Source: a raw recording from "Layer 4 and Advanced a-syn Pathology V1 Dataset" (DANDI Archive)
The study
Alpha-synuclein preformed fibrils, which seed Lewy-like aggregates, were injected into mouse primary visual cortex (V1), and neuronal calcium was later imaged in vivo. The collection covers layer 4 at 3-6 months and advanced pathology at 11-13 months.

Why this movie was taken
It is one of many runs, not chosen for its content. It shows V1 of live Thy1-jRGECO1a mouse 1160, 13 months after injection; the file does not say whether this mouse got fibrils or was a control. Two-photon imaging of jRGECO1a, a red calcium indicator in excitatory neurons that brightens when they fire; it does not label aggregates. The run is labelled DG, read as drifting gratings; stimulus times are not stored. Left: fluorescence. Right: dF/F of the same field, against each pixel's 30th percentile in this clip, black 0% to white +17%; fine speckle is noise and embossed edges are tissue motion. The clip lasts 59.6 s: 150 frames about 0.4 s apart, each averaging 4 raw frames (10 per s), from raw frames 214-813 of 1500. Frames were rigidly aligned and smoothed in space and time, so brief events are blurred; bleaching was not corrected. Scale not recorded; the view may be rotated or mirrored.

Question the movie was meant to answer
What calcium activity, if any, do excitatory neurons in this field show during a visual stimulation run, and where and when?

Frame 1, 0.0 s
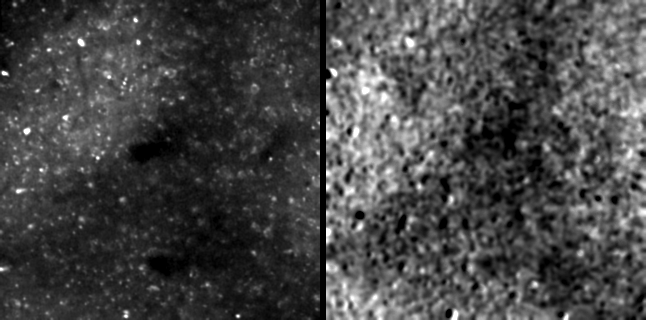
This is primary visual cortex in an aged mouse, where excitatory neurons receive visual input from the thalamus and from one another. When such a neuron fires, calcium enters through voltage-gated channels and binds jRGECO1a, which brightens within tens of milliseconds and fades over several hundred. In healthy V1, drifting gratings drive sparse subsets of orientation-tuned cells. The run asks whether neurons here still respond 13 months after injection, although neither fibril exposure nor stimulus timing is known.

At rest, the indicator shows dim somata, some ring-like because it is largely excluded from the nucleus, set in a haze of dendrites and axons that is brightest in one corner region. The two dark gaps are probably blood vessels, which lack indicator. The many compact bright spots are probably jRGECO1a accumulated in lysosomes, where it no longer reports calcium (PMC4846379), or age-related lipofuscin, rather than active cells; they cannot be read as synuclein aggregates.

The neuropil starts above baseline nearly everywhere, most in one patch of the brighter region and only slightly beside the central vessel. This could be shared low-level activity, but a focus shift or early bleaching would look similar. A few compact spots exceed baseline strongly, yet several have dark partners, indicating tissue displacement. No neuron is convincingly firing yet.

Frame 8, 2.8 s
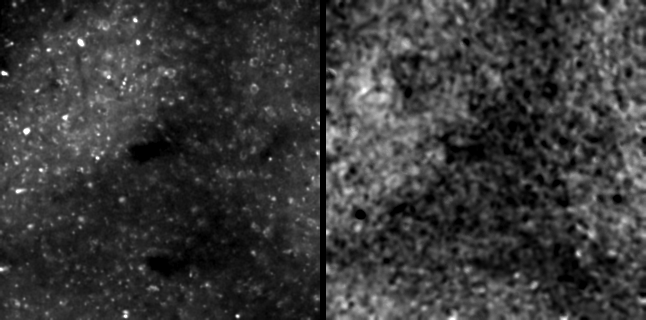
The excitatory network brightens briefly and together at about 2.0 s, without a discrete single-cell transient. The neuropil gains about 1% from 1.2 to 2.0 s and loses about 2.5% by 3.2 s, on both sides of the central vessel and in the far lower corner. Synchronous calcium entry into dendrites and axons would do this, but a small focal change could contribute, because compact bodies, whose indicator should not report calcium, dim by about 1% as well.

One patch of neuropil in the brighter-labelled region stands above its surroundings throughout, by about 6% at 2.0 s, then weakens and becomes patchier by 2.8 s. A local tangle of active dendrites and axons, perhaps with one or two somata, could produce this. However, no cell there shows the sharp rise and decay expected of a jRGECO1a transient.

Many compact spots that stood well above baseline at the start fade together within about 1.6 s while their raw brightness barely changes, as the whole field settles sideways. This supports the earlier reading that they were shifting in position rather than firing.

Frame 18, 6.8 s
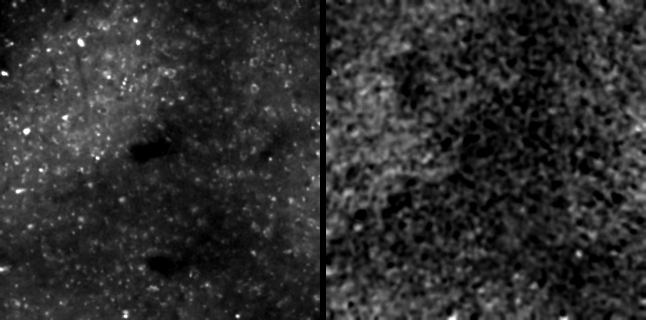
The excitatory network is settling toward its baseline, with no neuron producing a clear transient. The neuropil patch noted earlier outlasts the rest: it stays above its surroundings, with a few small foci, until about 6.0 s, and is much weaker by 6.8 s. jRGECO1a decays within about a second after brief firing, so a signal lasting this long would need repeated firing among local cells and their processes. Slow focus drift is at least as likely, because the foci brighten and dim without a shared sharp onset.

Below the patch, one compact spot brightens between 4.8 and 6.0 s, but a dark partner beside it marks displacement rather than calcium entry.

The neuropil dims across both the brighter region and the tissue on the far side of the central vessel. A decline this broad could be waning shared activity, but uncorrected bleaching or gradual axial movement would produce it too; no stimulus response can be inferred.

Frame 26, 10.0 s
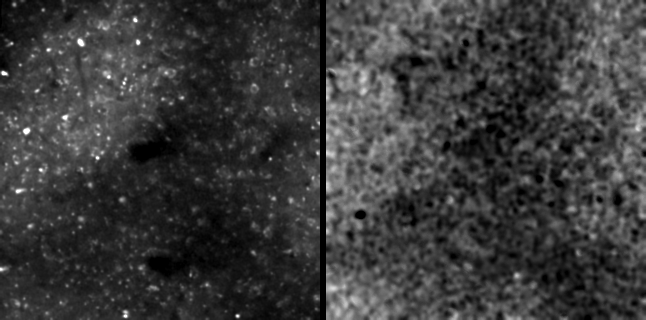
The excitatory network probably shows a shared increase in activity here, although still without a convincing single-cell transient. The neuropil dims slightly until about 8.4 to 8.8 s, then gains about 3% to peak at 10.0 s. The rise spans both sides of the central vessel and the far lower corner, and is weakest beside the vessel. Compact indicator-filled bodies keep the same contrast while the haze around them brightens, and the tissue shows no measurable change of depth. A blood-volume change or axial shift should alter those bodies too, so calcium entry into many dendrites and axons fits best.

The rise follows one at 2.0 s and a very small one at 6.0 s, so the peaks fall four seconds apart. In other grating runs of this dataset, including one from this mouse, the neuropil also brightens every 4.0 s, and it does not in this mouse's spontaneous run. A repeating visual stimulus is therefore a plausible driver, although three cycles cannot establish it.

The patch noted earlier is again the strongest site, with two adjacent foci standing out at 9.6 to 10.0 s. They could be active somata or processes, but their rise accompanies the wider change.

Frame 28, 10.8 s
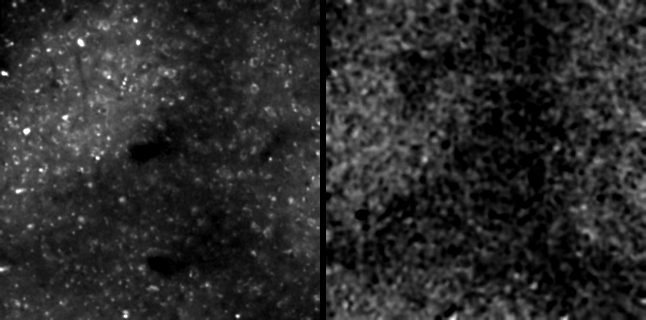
The shared increase is brief: neuropil signal dips slightly at 10.4 s, then falls by 10.8 s on both sides of the central vessel and in the far lower corner, losing about 3% by 11.2 s. A rise and fall lasting about two seconds fits a short volley of synchronous firing followed by calcium clearance and jRGECO1a's sub-second decay, and bleaching is too gradual to cause so quick a drop.

Movement contributes little. The sideways displacement visible along the edges of a few bodies is tiny and cannot by itself dim neuropil. The compact bodies lose about 1% of their contrast, roughly half the neuropil's loss, so a slight focal change may deepen the fall, but the same somata stay sharp and no depth change is evident. Shared activity remains the best explanation of the rise.

The neuropil patch loses its two foci along with the wider field, which weakens the case for independently active cells there. No neuron shows a discrete transient.

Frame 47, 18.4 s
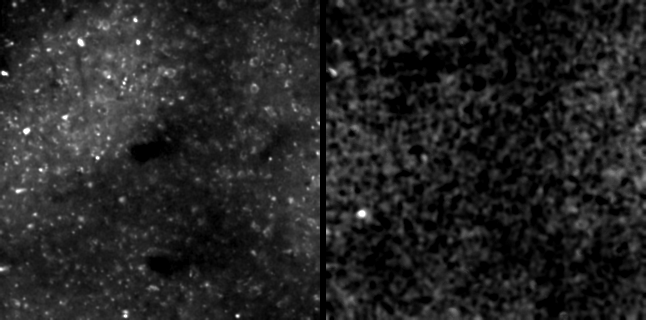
One compact body at the lower edge of the brighter region switches to a bright state and stays there. It is faint but visible until 13.2 s, then climbs; its contrast over its surroundings is almost three times the resting level by 14.4 s and nearly four times by 17.2 s, and it holds to 18.4 s. Neighbouring bodies change by only a few per cent, and neither its position nor the depth of the tissue shifts at onset, so a body drifting into focus explains it poorly.

The body is far smaller than a soma, so a varicosity, spine or small process with a sustained calcium rise is possible. The rise takes seconds, unlike a single burst reported by jRGECO1a. An alternative is a chemical change in an indicator-filled organelle: calcium-free jRGECO1a brightens as pH rises (PMC6422079), so loss of acidity could brighten it without firing. Nothing here separates the two.

The neuropil declines slightly overall, with weak rises at about 14.0 s and 17.2 s. These lie near the four-second sequence begun earlier, but each is only about 1%, and sideways movement accompanies the second.

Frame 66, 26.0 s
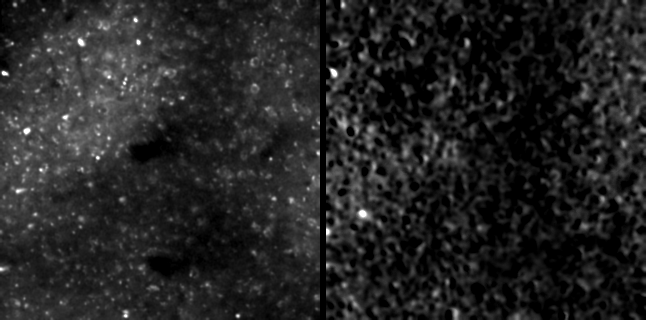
The compact body at the lower edge of the brighter region holds its signal through the whole interval and creeps higher, to about 4.5 times its resting contrast at 23.6 s, before easing back by 26.0 s. The display clips at +17% and hides these changes. jRGECO1a fades within about a second once firing stops, so a calcium explanation needs continued entry or failed clearance for over 10 s; a lasting pH change in an indicator-filled organelle remains an alternative. The tissue shifts slightly in depth at about 21.2 to 22.0 s, mottling bodies elsewhere, yet this one stays bright and in place, which argues against focus as the cause.

The neuropil is nearly flat from 18.4 to 23.2 s, so any shared response is very weak or absent over that stretch. It rises by about 1% at 25.2 s and falls by 26.0 s, with streaked or paired edges marking sideways movement, so this rise is ambiguous. Tissue on the far side of the central vessel stays slightly raised, while part of the brighter region remains below baseline. No soma shows a convincing transient.

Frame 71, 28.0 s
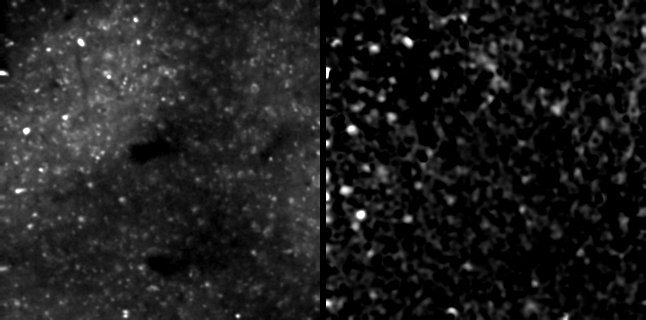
The tissue probably moves through the focal plane here, and that explains this interval better than a burst of firing. Its structure starts to change at 26.4 to 26.8 s and differs most from the rest of the run at 27.6 to 28.0 s. The neuropil rises modestly by 27.2 s, bodies across the field smear, and by 28.0 s the neuropil loses about 2% while many compact bodies in the brighter region rise above it. Other bodies dim at the same moment. Synchronous firing should raise somata and neuropil together, so these mixed, opposite changes point to a new depth, as do the fainter ring-like somata. The change has not reversed by 28.0 s.

The small initial neuropil rise could be shared activity, perhaps arousal preceding movement, but it merges with the jolt.

The bright body at the lower edge of the brighter region keeps its contrast throughout, although the bodies around it lose about a quarter of theirs. A signal that depended on a narrow position in focus should have changed here, so a real change inside the body, either calcium or indicator chemistry, is now the better explanation.

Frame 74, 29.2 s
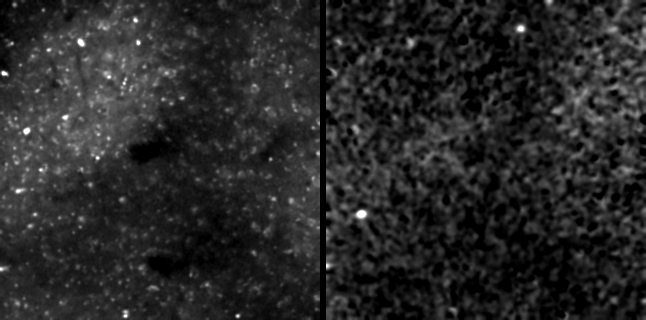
The tissue returns most of the way to its earlier depth, and the neuropil then rises in a way that could be shared firing. Most of the compact bodies raised at 28.0 s fade by 28.4 s and are near or below baseline by 28.8 s, so their signal probably came from the focal shift rather than calcium. A few bodies stay dimmer than before, so the plane is probably not quite the same.

The neuropil gains nearly 2% from 28.4 to 29.2 s, more clearly on the far side of the central vessel than beside it. Calcium entry into dendrites and axons would fit, but bodies and neuropil are still recovering from the shift, so refocusing accounts for part of this rise.

One ring-like neuronal soma in the dim tissue beyond the brighter region begins to brighten at 28.8 s and is about 30% above its resting level at 29.2 s, most strongly on one flank. The cell was already in view at rest and neighbouring bodies do not brighten with it, so calcium entry during firing is the likely cause; its decay will test this. The bright body at the brighter region's lower edge persists.

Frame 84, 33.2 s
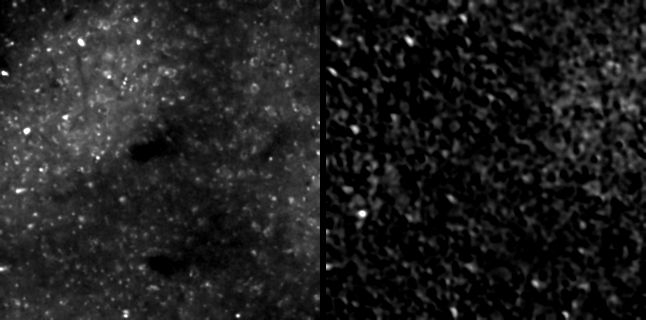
One ring-like soma in the dim tissue beyond the brighter region fires, giving the clip's clearest calcium transient so far. Its brightest flank peaks at 30.0 s, nearly 60% above rest, and the rest of its ring rises by about 15 to 25% with the same timing. The signal then falls to about a third of its peak by 31.6 s and is nearly gone by 33.2 s. The cell keeps its shape and the tissue its depth, so passage through focus is unlikely. In Thy1-jRGECO1a mice, responses to gratings halve within 0.2 s of their last peak (PMC6181368). A decay lasting over a second, even allowing for smoothing, suggests a burst tapering off or slow calcium clearance. The brightest flank could be thicker cytoplasm or an adjoining dendrite.

The neuropil peaks at about 29.6 s and weakens by 31.2 s, where the four-second sequence would place a rise, but recovery from the earlier depth change and streaked edges at 30.4 s keep it ambiguous. From 31.6 s, obliquely paired edges mark a sideways displacement that explains many newly bright bodies.

The bright body at the brighter region's lower edge begins a slow decline after 29.6 s.

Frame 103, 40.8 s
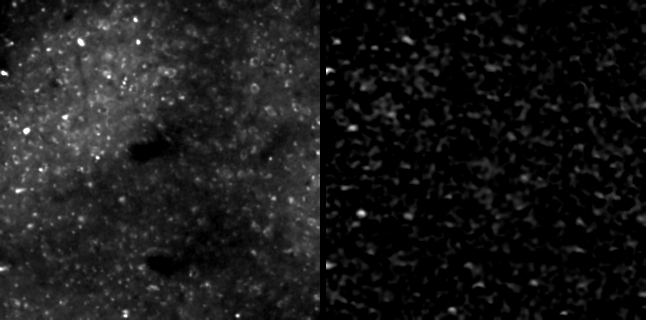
One soma-sized patch in the brighter region, near its edge toward the central vessel, gives a second candidate for brief firing. It is absent at 38.8 s, about 16% above rest at 39.6 s and gone by 40.8 s, which fits a short calcium entry and jRGECO1a's rapid decay. It appears while the neuropil dims, so a shared brightening cannot explain it, and neither a depth change nor a large displacement accompanies it. No distinct cell body stands out there at rest, so the source may be a dim soma or a cluster of processes.

The neuropil rises at 34.0 s, weakens by 35.2 to 35.6 s, rises again from 36.4 to 38.0 s and falls by 39.2 s, each swing about 2%. Compact bodies change by less than 1%, so waxing and waning calcium in dendrites and axons fits better than focus. Peaks at 34.0 and 38.0 s continue the four-second sequence, although the second rise starts early.

The bright body at the lower edge of the brighter region stays conspicuous but has lost about a third of its peak contrast by 40.8 s. Its smooth decline, about 27 s after onset, resembles slow clearance or chemical recovery more than departure from focus.

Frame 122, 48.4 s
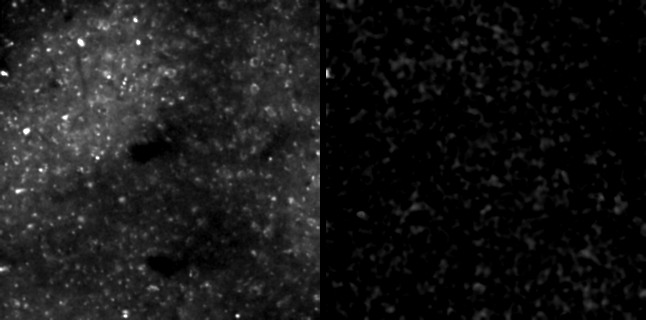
The bright body at the lower edge of the brighter region keeps declining slowly; its contrast falls from about three times its resting level at 40.8 s to about 2.4 times at 48.4 s. It remains distinct in the fluorescence. It only seems to vanish at about 43 s in the relative signal because its own raised level helps set the baseline, and there is no sudden loss there. Its position and sharpness do not change, so this gradual fall fits clearance of a long calcium load or recovery of an organelle's chemistry better than loss of focus.

The neuropil falls to a minimum at 43.2 s, recovers partly by 44.8 s, gains about 1.6% in all by 46.0 to 46.4 s across the field, and drops again by 47.2 s. This rise again lies close to a four-second step from the one at 38.0 s, while the intervening step near 42 s is barely raised. It lacks obvious paired edges and the compact bodies change by well under 1%, so weak shared calcium entry is likely, though movement or blood volume may contribute. No soma shows a convincing transient.

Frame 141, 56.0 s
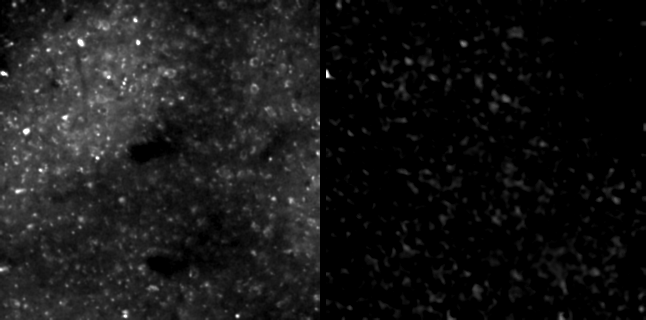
The excitatory neuropil shows another weak shared change here, but no soma shows a convincing transient. Its signal is low, with only a trace of a rise at about 50 s, then is raised by about 1% across most of the field at 52.0 to 54.0 s, and falls near or below baseline by 54.8 s. The peak at 54.0 s and the faint one at 50 s lie on the four-second sequence, while the swell at 52 s does not. This fits weak, unreliable entrainment of dendrites and axons by a repeating stimulus better than wholly irregular activity. Compact bodies change by almost as much, so a small focal or blood-volume change could explain any single rise.

As the neuropil falls, scattered compact bodies stand out at 54.8 to 56.0 s, including a close pair near the brighter region's edge. None shows a transient-like course.

The formerly bright body at the lower edge of the brighter region blends into the relative signal, but the fluorescence still shows it at about twice its resting contrast, declining slowly in place. It has therefore not left focus.

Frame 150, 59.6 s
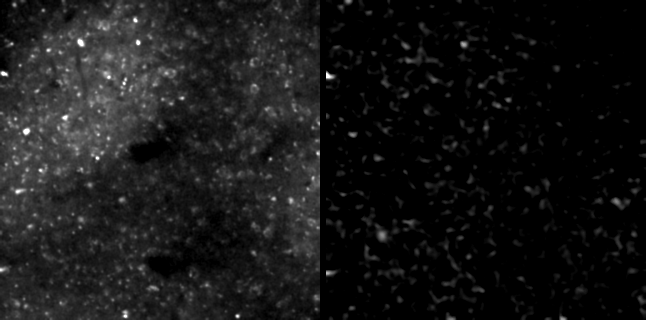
One small soma in the dim tissue beyond the brighter region gives a late candidate for firing. Its signal begins at 58.8 s and is about 12% above rest at 59.2 to 59.6 s, filling a soma-sized area with a faint ring-like outline. The abrupt onset fits calcium entry, and it appears as the neuropil dims, so a shared brightening does not explain it. The clip ends before any decay, and its last frame is noisier, so a body moving into focus remains possible.

The neuropil rises by about 1% again to 57.6 s and falls by about 1.5% by 59.2 s, while a patch within the brighter region fades later than the rest. The peak falls 3.6 s after that at 54.0 s and again fits the four-second sequence.

Overall, the clip offers one clear somatic transient, two weaker candidates and one body that stays bright for tens of seconds. The neuropil carries a weak rhythm with a period of 4.0 s and an amplitude of about 0.4%. Other grating runs in this dataset share that period and this mouse's spontaneous run lacks it, so a weak population response to the stimulus is probable. The clip cannot attribute that weakness, or the few active somata, to synuclein pathology.

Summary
In V1, firing lets calcium into excitatory neurons, where jRGECO1a brightens within tens of milliseconds and fades in under a second or so. Most somata here stay dim and steady, some ring-like because the indicator is largely excluded from the nucleus, amid neuropil and many bright compact bodies that are probably lysosomal indicator or lipofuscin.

The neuropil declines by about 7% over the clip, which bleaching or slow drift could produce. On top of this it swings up and down by 1 to 3%, most clearly at 2, 10, 29.6, 34, 38, 46, 54 and 57.6 s. These peaks fit a repeating 4.0 s cycle of about 0.4% amplitude that is strongest in labelled tissue and weakest near the vessels. At 27.6-28.0 s the neuropil dims while compact bodies brighten or dim, which fits tissue moving through focus.

One ring-like soma fires at 28.8-33 s, peaking nearly 60% above rest. Two weaker soma-sized candidates follow at about 39.6 s and 58.8-59.6 s. One body much smaller than a soma brightens from 13.2 s, peaks between 23 and 30 s, and declines slowly but is still raised at the end.

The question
The movie answers partly. The strongest single-cell activity is the ring-like soma in the dim tissue beyond the brighter region, which rises at 28.8 s, peaks at 30.0 s and is nearly back to rest by 33.2 s. The candidates at 39.6 s, near the brighter region's vessel-side edge, and at 58.8-59.6 s, in the dim tissue, are weaker; the last has no visible decay. Most other visible somata never produce a convincing transient.

The neuropil probably carries a weak, widespread population response. Its 4.0 s rhythm persists across the clip, and chance alone would produce it in well under 1% of cases. The four other grating runs examined, one from this mouse, show the same period, and this mouse's spontaneous run does not. The rhythm here is about a quarter as strong as in that other run. Stimulus times are not stored, so the 4.0 s cycle is inferred to be the stimulus, and tuning or response delay cannot be tested. Without treatment identity, neither the weak rhythm nor the sparse somata can be attributed to synuclein; in somatosensory cortex, fibril-seeded mice instead showed larger transients with unchanged decay (PMC8643497). Smoothing may also hide brief events.

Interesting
1. The small body at the brighter region's lower edge reaches about 4.5 times its resting contrast, keeps it through a depth shift that dims its neighbours by about a quarter, and is still about twice its resting contrast at 59.6 s. I am fairly confident that focus is not the cause. It could be a varicosity or spine with prolonged calcium elevation, or an organelle whose pH changed, since calcium-free jRGECO1a brightens as pH rises (PMC6422079); I cannot choose between them. Imaging with a pH-sensitive but calcium-insensitive red protein would separate these.

2. The 4.0 s neuropil rhythm is probably visual, with moderate confidence for this clip alone. A slight sideways movement shares the period, but compact bodies do not clearly follow it, so movement is an unlikely source. Recording stimulus times, running and pupil, and interleaving blank screens, would test it.

3. Neuropil and compact bodies change oppositely at 27.6-28.0 s. I am fairly confident that this is axial brain movement; that locomotion or arousal caused it is a guess. A static fluorophore would test it.

4. Bright compact bodies are abundant and mostly lack convincing transients. Lysosomal jRGECO1a, reported in V1 neurons (PMC4846379), or lipofuscin would explain them. Imaging several emission bands, then staining for LAMP1, lipofuscin and phosphorylated synuclein in fibril-injected and control mice, would identify them.

